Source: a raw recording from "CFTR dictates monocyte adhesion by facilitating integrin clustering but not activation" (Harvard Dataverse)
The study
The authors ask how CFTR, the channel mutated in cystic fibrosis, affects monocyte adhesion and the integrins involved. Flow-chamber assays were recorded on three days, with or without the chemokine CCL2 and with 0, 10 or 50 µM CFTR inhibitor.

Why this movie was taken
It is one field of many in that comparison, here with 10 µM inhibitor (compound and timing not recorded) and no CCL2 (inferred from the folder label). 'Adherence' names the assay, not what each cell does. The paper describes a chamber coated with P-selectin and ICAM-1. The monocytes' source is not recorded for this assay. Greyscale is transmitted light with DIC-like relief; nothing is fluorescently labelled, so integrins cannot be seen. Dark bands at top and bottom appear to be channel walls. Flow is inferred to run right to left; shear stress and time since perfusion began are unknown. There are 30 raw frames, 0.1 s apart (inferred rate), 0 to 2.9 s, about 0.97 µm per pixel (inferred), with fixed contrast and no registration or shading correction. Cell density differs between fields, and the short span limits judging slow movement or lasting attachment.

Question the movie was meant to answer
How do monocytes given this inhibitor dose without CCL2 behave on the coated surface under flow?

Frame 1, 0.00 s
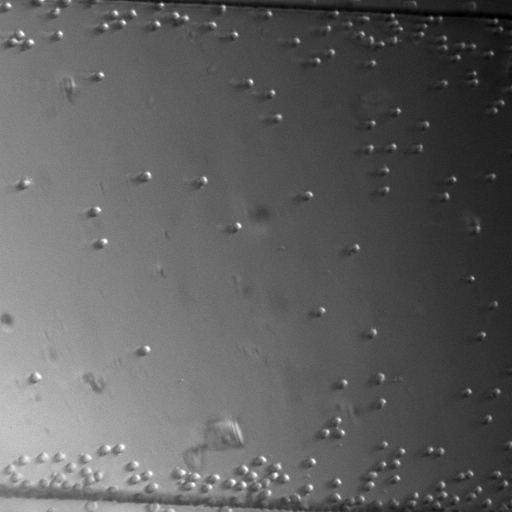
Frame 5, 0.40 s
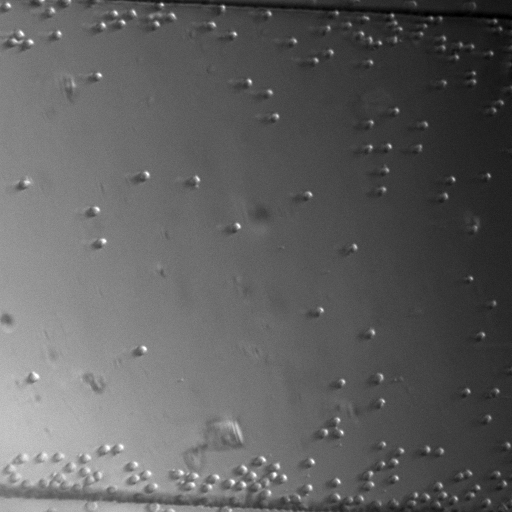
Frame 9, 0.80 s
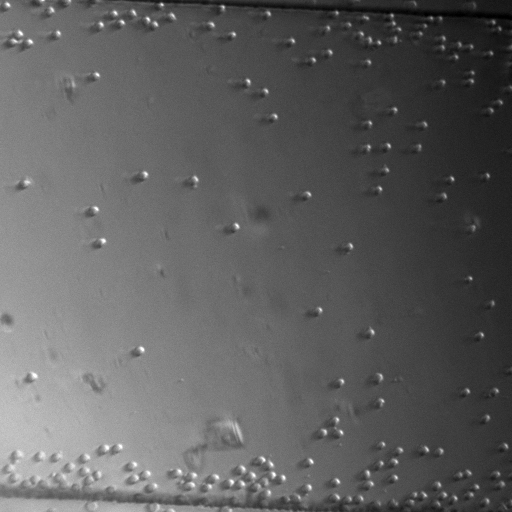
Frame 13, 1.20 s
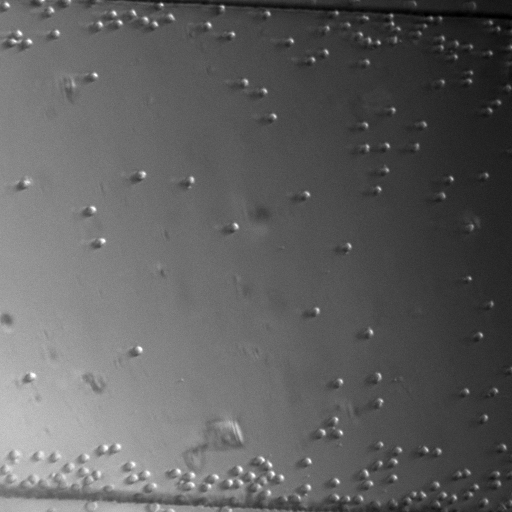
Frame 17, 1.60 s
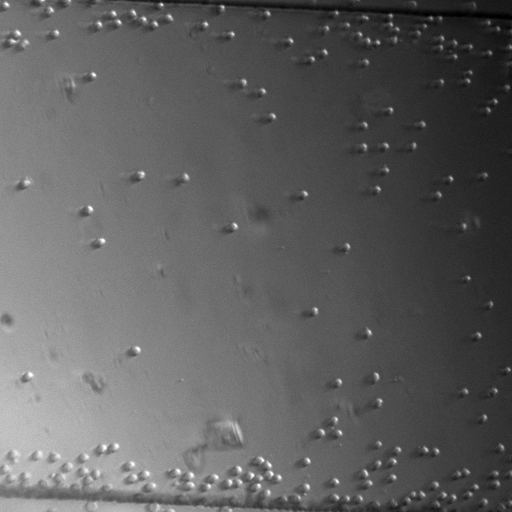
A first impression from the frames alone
Leader stalls, follower rolls into it, and both then hold. Seen: the leader slips ahead between about 0.3 and 0.8 s and opens a gap. It then hardly moves from about 1.2 s, while the follower creeps steadily until the two touch or overlap near 2.3-2.4 s. After contact neither advances clearly and the leader is not pushed forward. The notes do not describe this. Inference: the leader may have shifted from rolling to a more stable, possibly integrin-supported hold, and then blocked or captured the follower. This is a candidate for arrest starting during the record and for contact-induced stopping. A chance selectin pause and slow flow near the wall are plain alternatives.

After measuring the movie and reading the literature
Follower catches a rolling monocyte; neither stops
In one pair of monocytes under flow, a faster cell caught up with a slower one ahead of it, and the two did not stop as first noted but crept on at about the same speed for the last second of the record.

Missing tests first. The source paper could not be opened, integrins are unlabelled, and 2.9 s cannot show lasting arrest. The test that went against a pushing or doublet story: in 10 catch-up events over six movies the leader was faster afterwards in only 3, and the two cells' speeds matched at the end in only 2.

What is seen concerns one pair. Two monocytes lie in line with the flow near the lower wall. The front one slips about 4 px in 0.6 s, opening the gap from 11.1 to 14.65 px, then slows to 0.81 px/s. The rear one, almost still at first, moves at 5.4 px/s and catches up. So far the first reader was right. The reader then saw both hold. They do not: from about 2.0 s the gap stays at 9.46 +/- 0.04 px while each advances about 1.8 px at 1.7 px/s, far above drift (0.02 px) and localisation noise (0.07 px). Matching only the outer halves gives the same joint shift, so image overlap did not make it. The displacement is under two pixels in a second and is easily missed by eye.

The arrest reading is therefore not supported. In 0 of 10 catch-ups were both cells under 0.5 px/s at the end. Ordinary stop-and-go rolling is enough for the leader: 37 of 62 isolated cells with a similar slow spell at some point went on for 1.1 s at twice the speed or more, 101 of 265 windows. Jerky rolling on P-selectin is in print, as are jumps at tether breaks.

Whether contact slowed the follower is inferred. Steady gaps are commoner at touching distance (16 of 60 pairs at 9-11 px) than just beyond (4 of 86 at 11-14 px), and this pair's gap is steadier than 22 of 22 equal-speed isolated pairs in the movie, though about 13 of 367 pairs overall are as steady. Whether the follower pushed the leader is doubtful: the leader sped up at 1.70 s, with the gap still 10.6 px, before the follower slowed at 1.95 s.

Limits. The frames are raw, single-plane and unaveraged, so projection or averaging cannot have produced this; a 2D view cannot show true contact, and the short excerpt can make a slow spell look like arrest. Only cells tracked in all 30 frames were counted, event counts vary from 7 to 19 with threshold, and the follower's slowing is partly built into the event rule. The single inhibitor-free field gave no events; nothing follows about dose. This is an ordinary rolling encounter, misread as a stop.

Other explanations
(1) Leader arrests, blocks the follower and both hold: under 3% for this record; both advance 1.8 px, and 0 of 10 catch-ups end with both cells under 0.5 px/s. An arrest after 2.9 s cannot be tested. (2) The follower pushes the leader out of its slow spell (about 10%). For: close timing, and step-to-step motions correlate at 0.66 (4.2% of isolated pairs reach this). Against: the leader speeds up about 0.25 s before the gap settles, the leader is faster afterwards in only 3 of 10 events, and in 1 of 7 events aligned within 45 degrees of the flow, which is this pair itself; slow isolated cells do the same unaided. (3) Similar speeds by chance, no coupling (about 25%): for, 13 of 367 surrogate pairs are as tight and 8 of 10 catch-ups do not match speeds; against, 0 of 22 in this movie. (4) Overlap or detector bias (about 5%): outer-half templates move equally. (5) Slow movement near the side wall: median 1.75 px/s in the strip y 448-511 against 3-4 px/s mid-channel; it may set the common speed but not the fixed gap. (6) Cell-cell bonds such as L-selectin/PSGL-1, or reduced drag behind a neighbour: untestable here.

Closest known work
Nearest: PMC1839892 (opened in passages), a simulation paper that describes irregular, jerky stop-and-go leukocyte rolling and cites average pauses of 0.1-0.16 s for neutrophils on P-selectin. Same: slips and slow spells of a rolling cell. Differs: single neutrophils and shorter pauses. PMC4928115 (opened in passages): each tether break gives a rolling mouse neutrophil a forward microjump; resembles the leader's slip, but tethers are seen there and not here. PMC3281875 (opened in passages): drag per sphere is least when two spheres touch, and moving tumour cells are caught downstream of an adherent neutrophil; related flow physics, different cells, no two rolling monocytes. PMC4474963 (opened in passages): single-cell tethering simulation. PMC13685610 (opened in passages): same group, integrin clustering. Left over and not found in the searches: one pair keeping a fixed gap while moving, a single case and not a finding.

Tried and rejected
Drift, brightness change and duplicated frames. Detector bias at the touching edge (the first version, a check, returned nothing). Contact-induced arrest of both cells, 0 of 10. Pushing, 3 of 10 leaders faster. The onset fit failed in a check and was rerun in a check. Inhibitor or CCL2 dependence not judged: few events, unequal density, one field for most conditions. CORRECTIONS to the earlier version: it gave 4 of 10 leaders faster (3 of 10 is right), 279 isolated cells (280 is right) and a self-contradicting movie count (3 of 5 is right).

